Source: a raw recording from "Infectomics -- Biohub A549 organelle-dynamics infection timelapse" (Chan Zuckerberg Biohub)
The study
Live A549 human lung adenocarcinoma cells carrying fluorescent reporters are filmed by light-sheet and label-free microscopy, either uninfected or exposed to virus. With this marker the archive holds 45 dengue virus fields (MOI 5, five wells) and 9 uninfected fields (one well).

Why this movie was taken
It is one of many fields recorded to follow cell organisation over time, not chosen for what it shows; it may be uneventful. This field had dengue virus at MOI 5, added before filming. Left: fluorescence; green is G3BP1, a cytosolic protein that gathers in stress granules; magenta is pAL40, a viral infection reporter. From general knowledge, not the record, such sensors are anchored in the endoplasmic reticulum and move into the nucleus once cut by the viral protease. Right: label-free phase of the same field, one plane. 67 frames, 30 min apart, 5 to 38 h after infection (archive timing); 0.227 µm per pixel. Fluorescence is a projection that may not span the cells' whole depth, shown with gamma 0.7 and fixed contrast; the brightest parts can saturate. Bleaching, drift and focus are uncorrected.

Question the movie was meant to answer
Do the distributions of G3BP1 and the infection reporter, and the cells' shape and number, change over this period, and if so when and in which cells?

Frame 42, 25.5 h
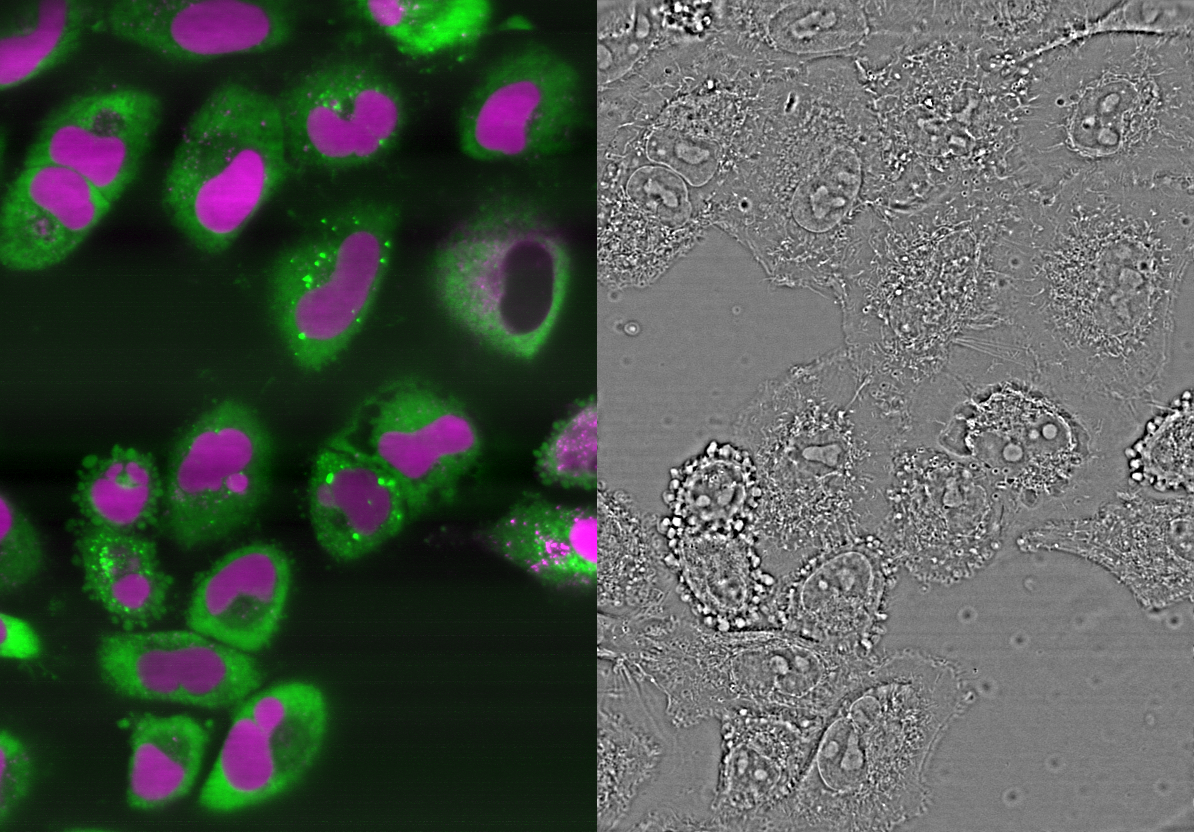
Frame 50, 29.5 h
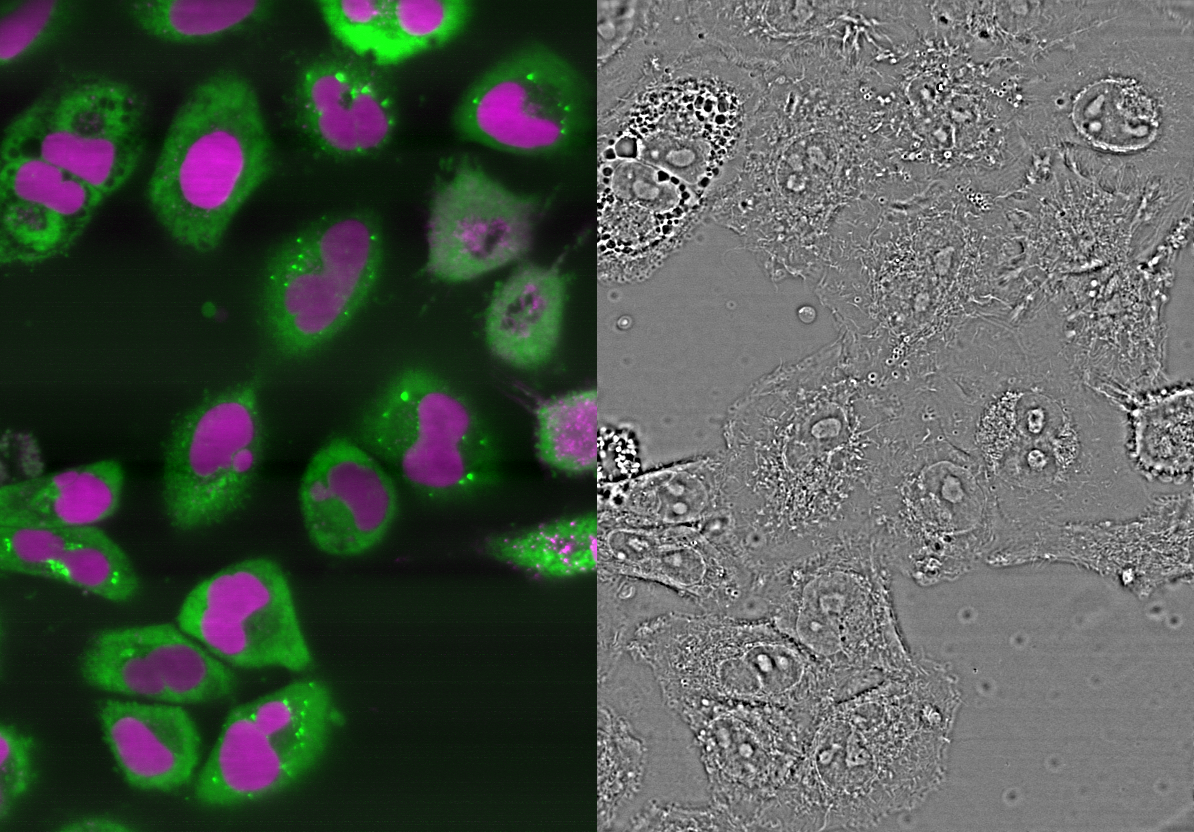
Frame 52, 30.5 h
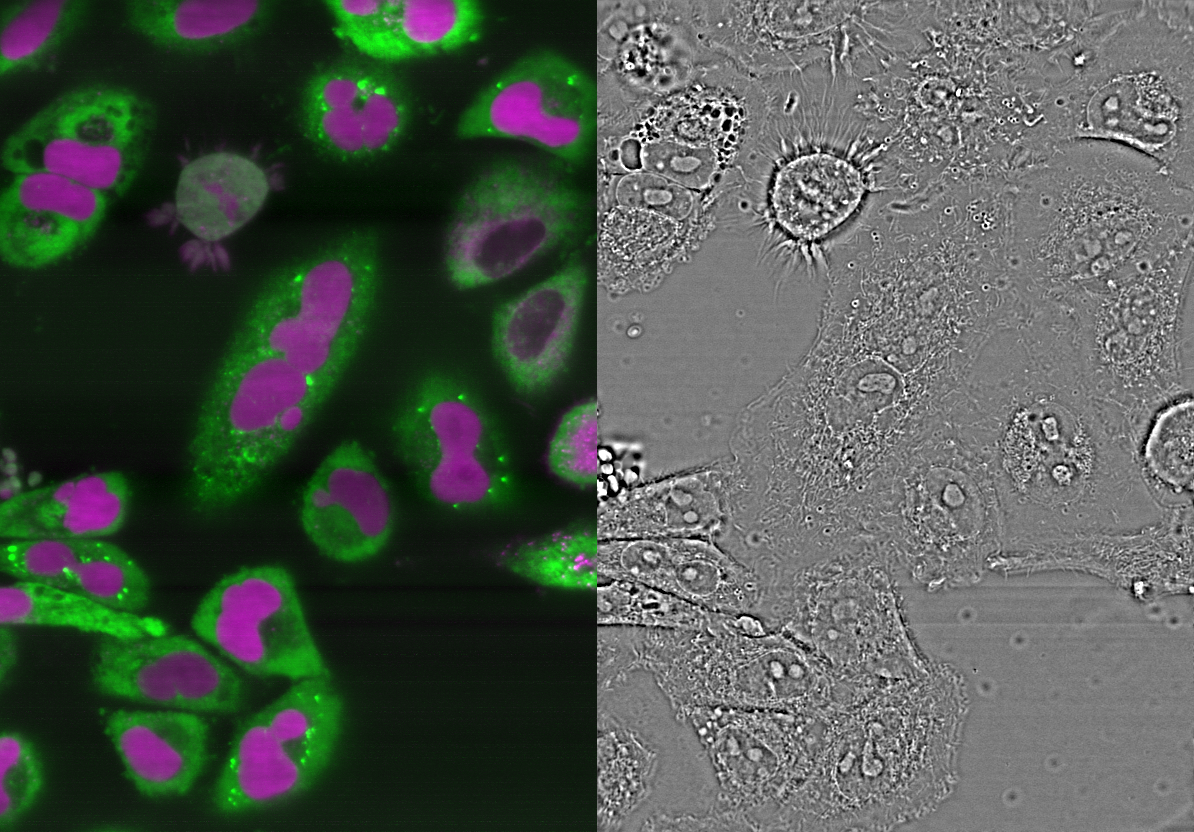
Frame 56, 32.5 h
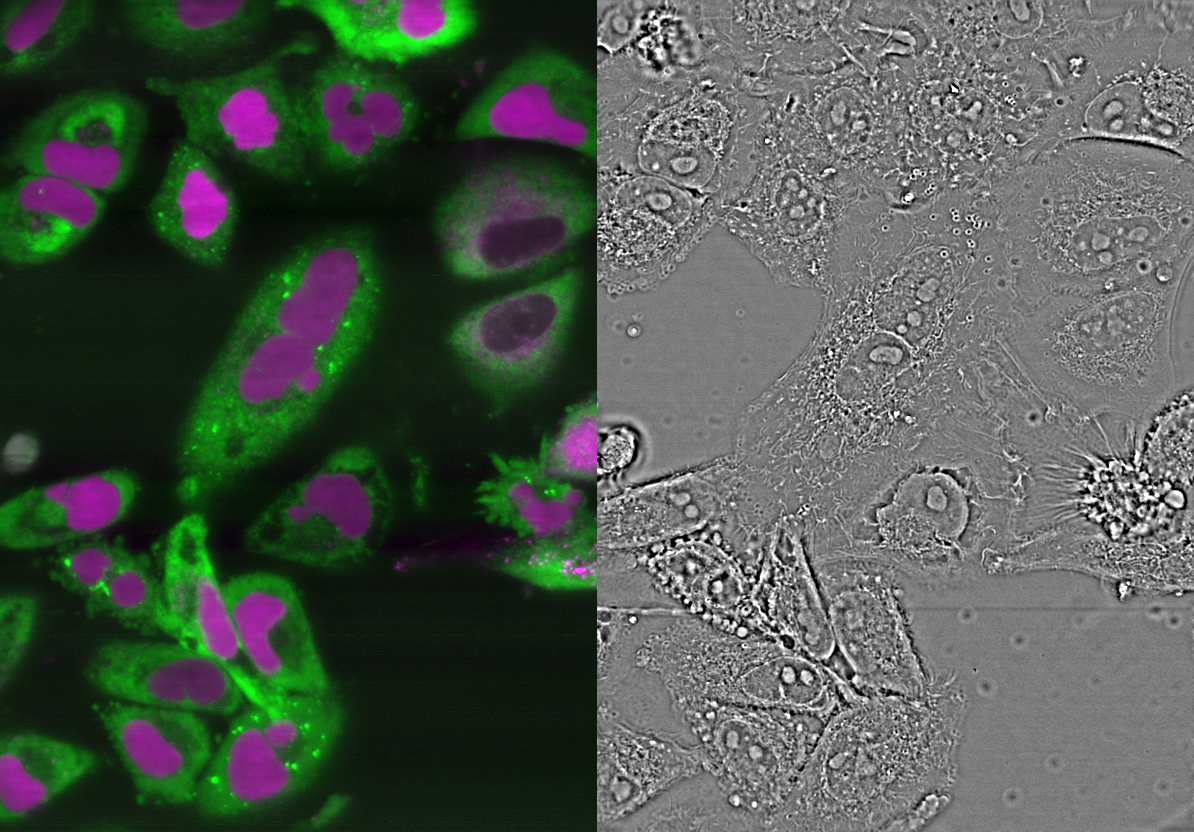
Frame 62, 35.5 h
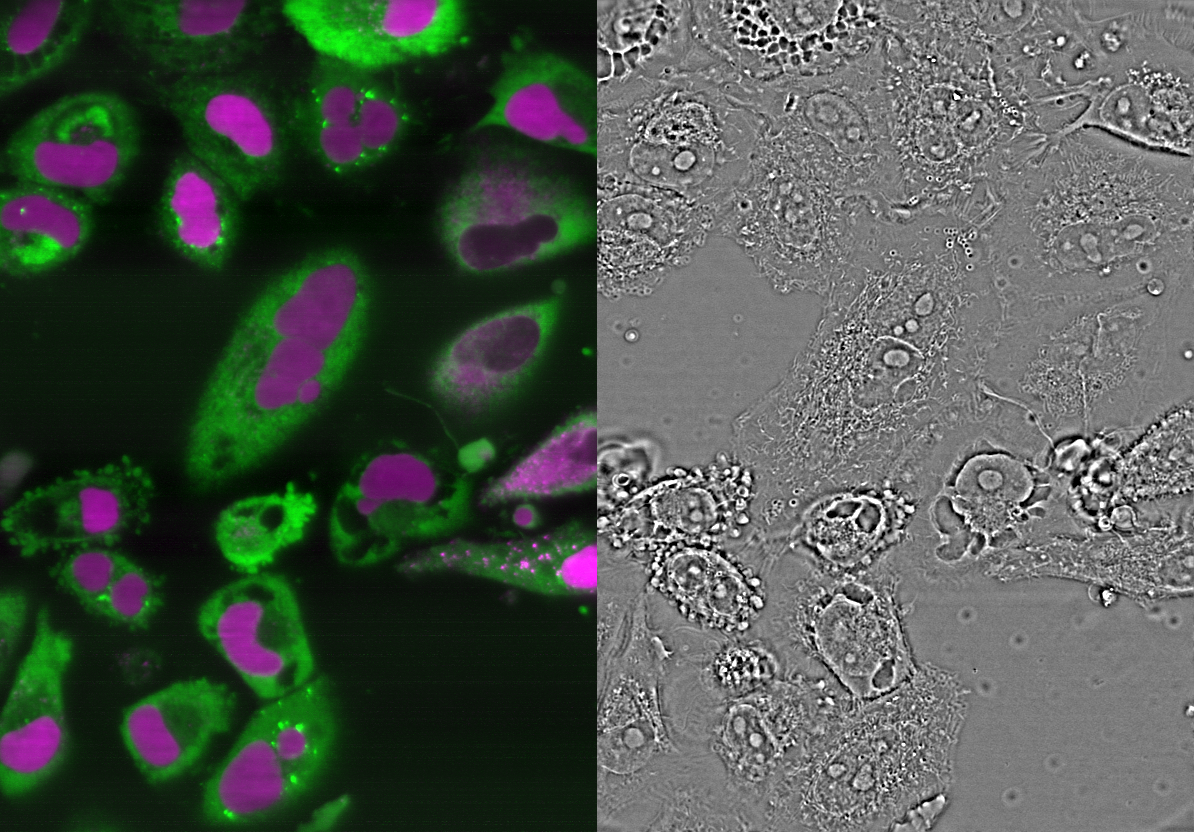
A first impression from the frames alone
Two interphase pAL40-positive cells merge within about an hour, and their nuclear pAL40 equalises. Seen: the cells are separate at 29.5 h apart from a faint bridge. G3BP1 is continuous between them at 30.0 h. By 30.5 h both nuclei lie side by side in one body, the brighter nucleus has dimmed and the dimmer one brightened until they match, and they stay together for more than 6 h. Inference: opposite nuclear changes imply shared cytoplasm and shuttling of cleaved reporter, which overlap alone would not give. Dengue fusion protein normally needs acidic pH, so fusion of A549 cells at neutral pH would be unexpected. Reopening of an old cytokinetic bridge is the main alternative, although the two were apart since 5 h.

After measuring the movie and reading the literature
Two separate dengue-infected cells appear to fuse
In one film of dengue-infected lung cancer cells, one pair of neighbouring cells that had been apart for a day became one body within about half an hour and the infection reporter in their nuclei evened out, but a single event, with no membrane marker, cannot show whether the virus was the cause.

First, what is missing. No membrane marker or 3D stack was available, no two-colour mixing or envelope block can be run on these films, and mergers were not counted over the archive. The one quantitative prediction that could be tested, conservation of nuclear reporter, failed: the sum rose 22% and the lower nucleus lost mean but not integrated signal, because it spread.

What is seen is one event, in 1 of 4 infected movies. Two A549 cells with cleaved reporter in their nuclei were separate neighbours from 5 h, and neither was seen to divide. Their nuclear levels were alike until about 20 h and then differed by 20% or more for the seven hours before the event, which argues against an open bridge over that time.

At 29.5 h only a thin extension from the lower cell pointed at the upper one. At 30.0 h G3BP1 filled the gap, at about 33-39 units where it had been 6-8. In the same half-hour mean reporter rose from 25.4 to 35.4 in the upper nucleus and fell from 39.7 to 35.4 in the lower; their ratio went from 1.56 to 1.00 and stayed within 0.91-1.18 for over six hours, though the ratio had also been unsteady just before. A nearby nucleus was flat. Only 4 of 1,852 nuclear transitions in the four infected movies were as large as the upper nucleus's. In phase the nuclei abut in one granular cytoplasm, and at 37-38 h the body rounded up as a unit. I infer fusion, at about 83%.

Could projection have produced it? Projection, flattening and light-sheet shadow stripes can change brightness and probably account for part of it, including the rise in the sum. They can also hide a membrane between overlapping cells. They do not easily explain equalisation in the same step as the shape change, or joint rounding later.

The cause is untested. I saw no clear merger in three other infected and two uninfected fields, but uninfected nuclei carry no tracer and frames were sampled, so this is not evidence of absence. Flavivirus syncytia are described in insect cells (PMC3118360, opened), and cancer cells can fuse without virus (abstract of PMC8582398). The record has no paper, and my searches, of open titles and abstracts only, found no film of dengue-exposed human lung cells fusing. What is left as new is this single timed case, of a known kind.

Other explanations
1. Re-opening of an old cytokinetic bridge between sisters: about 8%. For: neighbours throughout, levels alike at 15-20 h, birth before 5 h unseen. Against: no division after 5 h, at least 24.5 h apart, levels diverged by 20% or more for the last 7 h, no persistent bridge visible.
2. Overlap or close apposition without fusion: about 7%. For: 2D projection; L's integral does not fall. Against: no G3BP1 boundary, equalisation in the same step, 7 h of unity and joint rounding.
3. Illumination, focus or flattening alone: about 1-2%. For: sum up 22%, shadow stripes, L spreading. Against: opposite-sign means, the nearby nucleus flat, bodies merge in shape.
4. Engulfment: under 1%. No vacuole around either nucleus.

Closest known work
Nearest opened: PMC3118360 (passages). Yellow fever E protein expressed from baculovirus makes insect Tn5B cells multinucleate; the paper calls syncytia a typical flavivirus effect. Same: flavivirus-linked multinucleation. Differs: insect cells, expressed E, endpoint images. Left as new: one live, timed merger of a dengue-exposed human A549 pair with reporter equalisation, cause unknown.
PMC6199859 (opened at passages): staurosporine makes A549 cells polynucleate; differs, drug-induced, no merger reported in the passages read.
Not opened, abstracts only: PMC6071280, Zika E or prME fuses insect cells; PMC3206597, dengue fuses within acidic endosomes; PMC8582398, cancer cells can fuse, with viral and endogenous retroviral fusogens.

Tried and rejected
Illumination as sole cause of the nuclear change: rejected, on one nearby flat nucleus. Reporter conservation: tested, not met. Candidate merger in an uninfected field: traced frame by frame; one cell rounds and divides at frames 53-54 and its daughters stay side by side, so not counted; failed separation of those daughters is not excluded. Crowded clusters in well A3: no merger established, though overlap makes them hard to judge. Touching pair in well B1, frames 35-38: separates again. Frame-33 screen hits: mislinked or newly divided cell. Not checked: two listed uninfected fields, one listed infected field, the rest of the archive, the 3D stack.

